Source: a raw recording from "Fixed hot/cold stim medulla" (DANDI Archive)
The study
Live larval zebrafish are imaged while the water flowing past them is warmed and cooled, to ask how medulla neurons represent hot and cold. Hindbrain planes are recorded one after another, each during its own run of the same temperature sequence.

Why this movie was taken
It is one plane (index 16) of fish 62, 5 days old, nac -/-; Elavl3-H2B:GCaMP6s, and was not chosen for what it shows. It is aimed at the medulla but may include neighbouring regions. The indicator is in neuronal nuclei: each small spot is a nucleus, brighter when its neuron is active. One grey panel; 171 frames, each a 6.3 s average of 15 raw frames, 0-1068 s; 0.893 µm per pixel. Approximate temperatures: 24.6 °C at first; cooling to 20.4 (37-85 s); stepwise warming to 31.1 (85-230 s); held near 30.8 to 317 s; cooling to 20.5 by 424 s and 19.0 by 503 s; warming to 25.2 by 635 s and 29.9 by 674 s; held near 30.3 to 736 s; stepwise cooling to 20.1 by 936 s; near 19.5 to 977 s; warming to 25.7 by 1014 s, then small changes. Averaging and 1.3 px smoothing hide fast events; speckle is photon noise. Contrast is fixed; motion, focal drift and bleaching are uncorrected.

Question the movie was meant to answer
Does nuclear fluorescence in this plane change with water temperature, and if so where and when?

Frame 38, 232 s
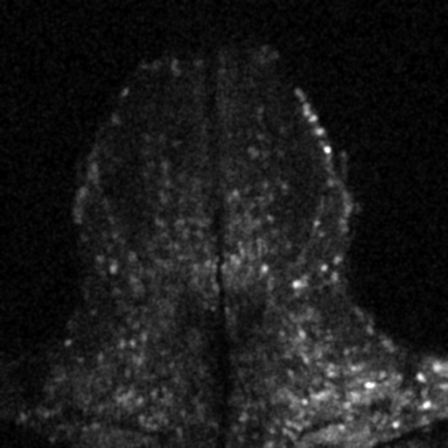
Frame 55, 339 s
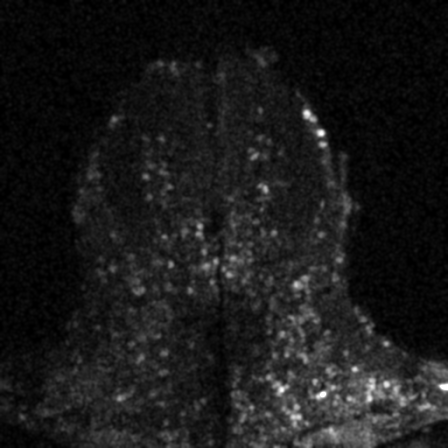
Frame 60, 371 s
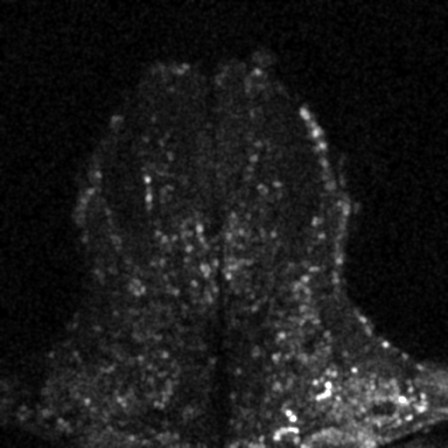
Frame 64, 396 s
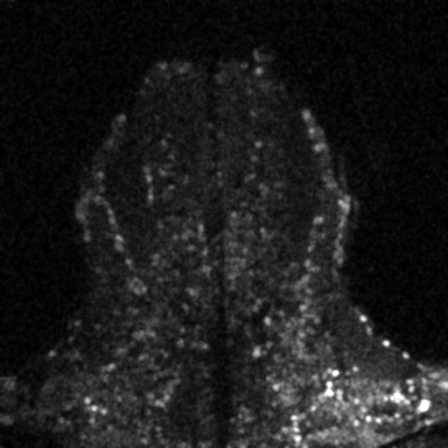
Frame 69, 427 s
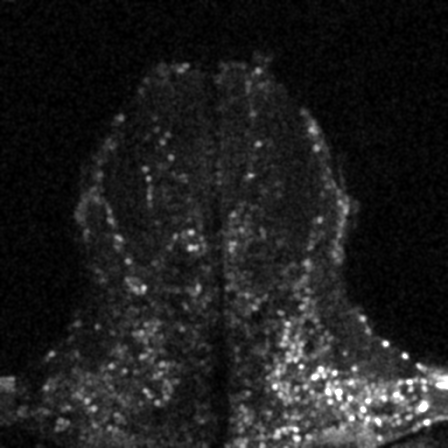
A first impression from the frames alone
Possible transient heat-ramp cluster, lit near the top of both warmings and dimmer during the hot hold. Seen: nuclei at nearly the same place are bright at 214 and 239 s and again at 660-666 s, as the water nears 29-31 °C. The cluster is largely reduced to one spot by 270 s and is weak by 697 s, although the water stays hot. The notes mention only the second dimming. Inference: this could be a mirror image of the transient cold response, driven by warming within a hot range, with adaptation. Tissue streaks at 232 s, so the first episode could be movement, and the late-warming depth may simply recur.

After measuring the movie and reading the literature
One neuron flickers on as water warms
In one image plane of one young zebrafish, a single spot the size of a nerve-cell nucleus lit up near the end of two warmings and faded while the water stayed hot, but the rest of the reported 'cluster' was made of different nuclei, and tissue movement or swim-related activity could not be ruled out.

Limits first. The decisive tests, a depth marker in the same nuclei and a tail record, are absent from this movie, and none of the five other movies cleanly repeats the finding.

The first reader saw a compact cluster beside the dark voids that lit near the top of both warmings and faded during the hot hold. Of nine nuclei I traced there, one, A (354,395), does this clearly and a neighbour 6 px away weakly. A rises from about 0.35 to 0.97 at 208-226 s and from about 0.35 to 0.92 at 655-666 s, and returns to near 0.36 by about 260 s and 715 s while the water is still near 30-31 °C. The others are a mixture: a nucleus sustained in heat, which is the 'one spot' left at 270 s; one lit at middle temperatures; and two that peak just after the movement frame at 232 s with no matching burst in ramp 2.

Is A's change neuronal? In all six movies the tissue is displaced more at the ramps than in the hot hold, and in fish 88 a tissue shift accompanies a mass lighting at both ramps. I first relied on A's neighbours changing little, but a positive control showed that this test misses real shifts, so I withdraw it. What remains is that dim tissue structure, a measure that does detect those shifts, is stable at A's ramp-2 onset and offset, and that A starts before the streaked frame in ramp 1. The ramp-1 offset is contaminated. Real activity of some cause is about 70% likely; a recurring focus change about 25%.

Does it mirror the cold transient, driven by warming in a hot range with adaptation? Only in part. A exceeds 0.5 in five of five warmings ending at or above 25.7 °C (two of them weakly) and in none of two ending at 23.6 °C, so the range is 'warm', not 'hot'. It stays raised in a small cooling at 1030-1056 s, and each episode has a second hump after the ramp. Warming rate, warm-evoked swimming or arousal, and a mixture all fit; the movement proxy is ordinary at the ramp-2 onset but is blind to brief flicks. Chance is not clearly excluded: A's index (10.6) lies within the shift-null range (maximum 17.2).

No source paper was found (searches 4-30). The nearest paper opened, PMC10310322, cites rate-of-change temperature neurons in larval zebrafish and reports hindbrain behaviour neurons, so a transient warm response is a new instance of a known kind. A depth-tracked recording with tail tracking and repeated ramps above and below 25 °C would decide it.

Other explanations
1. Recurring depth change driven by temperature or flow (about 25%). FOR: y shift in ramp windows exceeds that in hot holds in all 6 movies (for example plane 11 1.47/1.87 against -0.47/-0.70 px; fish 88 3.0/4.1 against 0.9/1.4; plane 16 0.56/0.44 against -0.13/-0.50). Frames 35 and 105 match across the rest of the field (0.81). In fish 88 a tissue shift coincides with a mass 'ramp' lighting (dim-structure similarity 33-35 0.635, median 0.914). The neighbour test cannot exclude it. AGAINST: dim structure is stable at A's ramp-2 onset and offset, and that measure does detect known shifts. A shift too small for it, yet enough to bring A into focus, remains possible.
2. Motor or arousal activity triggered by warming (about 20%). FOR: field streak at 232 s; irregular double peaks; activity in the late 25-26 °C period including cooling; C, F and H burst around 1040 s. An image-based movement proxy is at the 82nd-88th percentile at frames 34-35. AGAINST: the proxy is ordinary at the ramp-2 onset (47th-52nd percentile, frames 105-107) and correlates with A only at r = 0.21. 6.3 s averages hide brief tail flicks, and no tail record is available.
3. Chance coincidence of a spontaneously active neuron with the ramps (about 4%). FOR: 10.6 is inside the shift-null range (90th percentile 8.8, maximum 17.2), and A was selected from these same frames. AGAINST: no frame above 0.5 outside the warm-phase periods.
4. Photon noise or display saturation (about 1%). AGAINST: change more than 10 times quiet SD. Saturation affects height only.

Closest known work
NEAREST OPENED: PMC10310322 (passages read; Costabile et al. 2023 eLife, MINE). Same: larval zebrafish, H2B:GCaMP6s, two-photon, stimulus-driven and mixed thermal/behaviour neurons. Its text states that earlier work (Haesemeyer et al. 2018) identified neurons computing the rate of change of temperature, and that behaviour-driven neurons are enriched in hindbrain. Differs: random sine-wave laser heat, not slow flow ramps through cold and heat. LEFT AS NEW: only the particular profile of one nucleus (silent on warming below about 24 °C, on above about 25.7 °C, lapsing in a hot hold), unreplicated.
PMC12151342 (passages read; Anderson et al. 2025). Same: organism and thermal question, mixed-selectivity neurons. Differs: behaviour and modelling.
PMC9946826 (passages read; mouse insular cortex). Same: transient and sustained thermal responses. Differs: sustained warm and transient or sustained cool responses, mammal.
PMC10624821 (Drosophila thermosensory ON responses; search abstract only, not opened). Same: transient responses to temperature change. Differs: insect.
PMC5985529 (Haesemeyer et al. 2018) and PMC10849091 (Palieri et al. 2024), ids from a reference list, could not be opened.

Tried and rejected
- Same cluster in both episodes: rejected; only A, and weakly A2, are shared.
- Hot-only threshold (29-31 °C): rejected; A exceeds 0.5 in 5 of 5 warmings ending at or above 25.7 °C.
- Field streak at 232 s as the cause of onset: rejected; A is lit three frames earlier.
- Population class: rejected in this plane, 17 nuclei against a shift-null mean of 12.7 and maximum of 55.
- Neighbour-change test as evidence against a depth shift: withdrawn. It does not flag real shifts in fish 88 (76th and 84th percentile), a synthetic slip (67th) or the movement frames 38-40 (67th).
- Fish 88 as replicate (52 nuclei with index above 4): looked convincing, rejected as clean support because its tissue shifts at both ramps.
- Signed depth from silhouette width or similarity to plane 11: too noisy, correlation about 0.3.
- Movement proxy from frame differences: weak relation to A, r = 0.21.
- Neighbouring planes at one-nucleus spacing: not available (only indices 1, 5, 11).
- Could processing make it? 6.3 s averaging and 1.3 px smoothing can merge A with A2, hide fast events and blur movement, and the fixed contrast clips peaks, but none of these would by itself produce a tenfold-SD rise at two ramps. A single uncorrected optical plane could, through focal drift (rival 1).

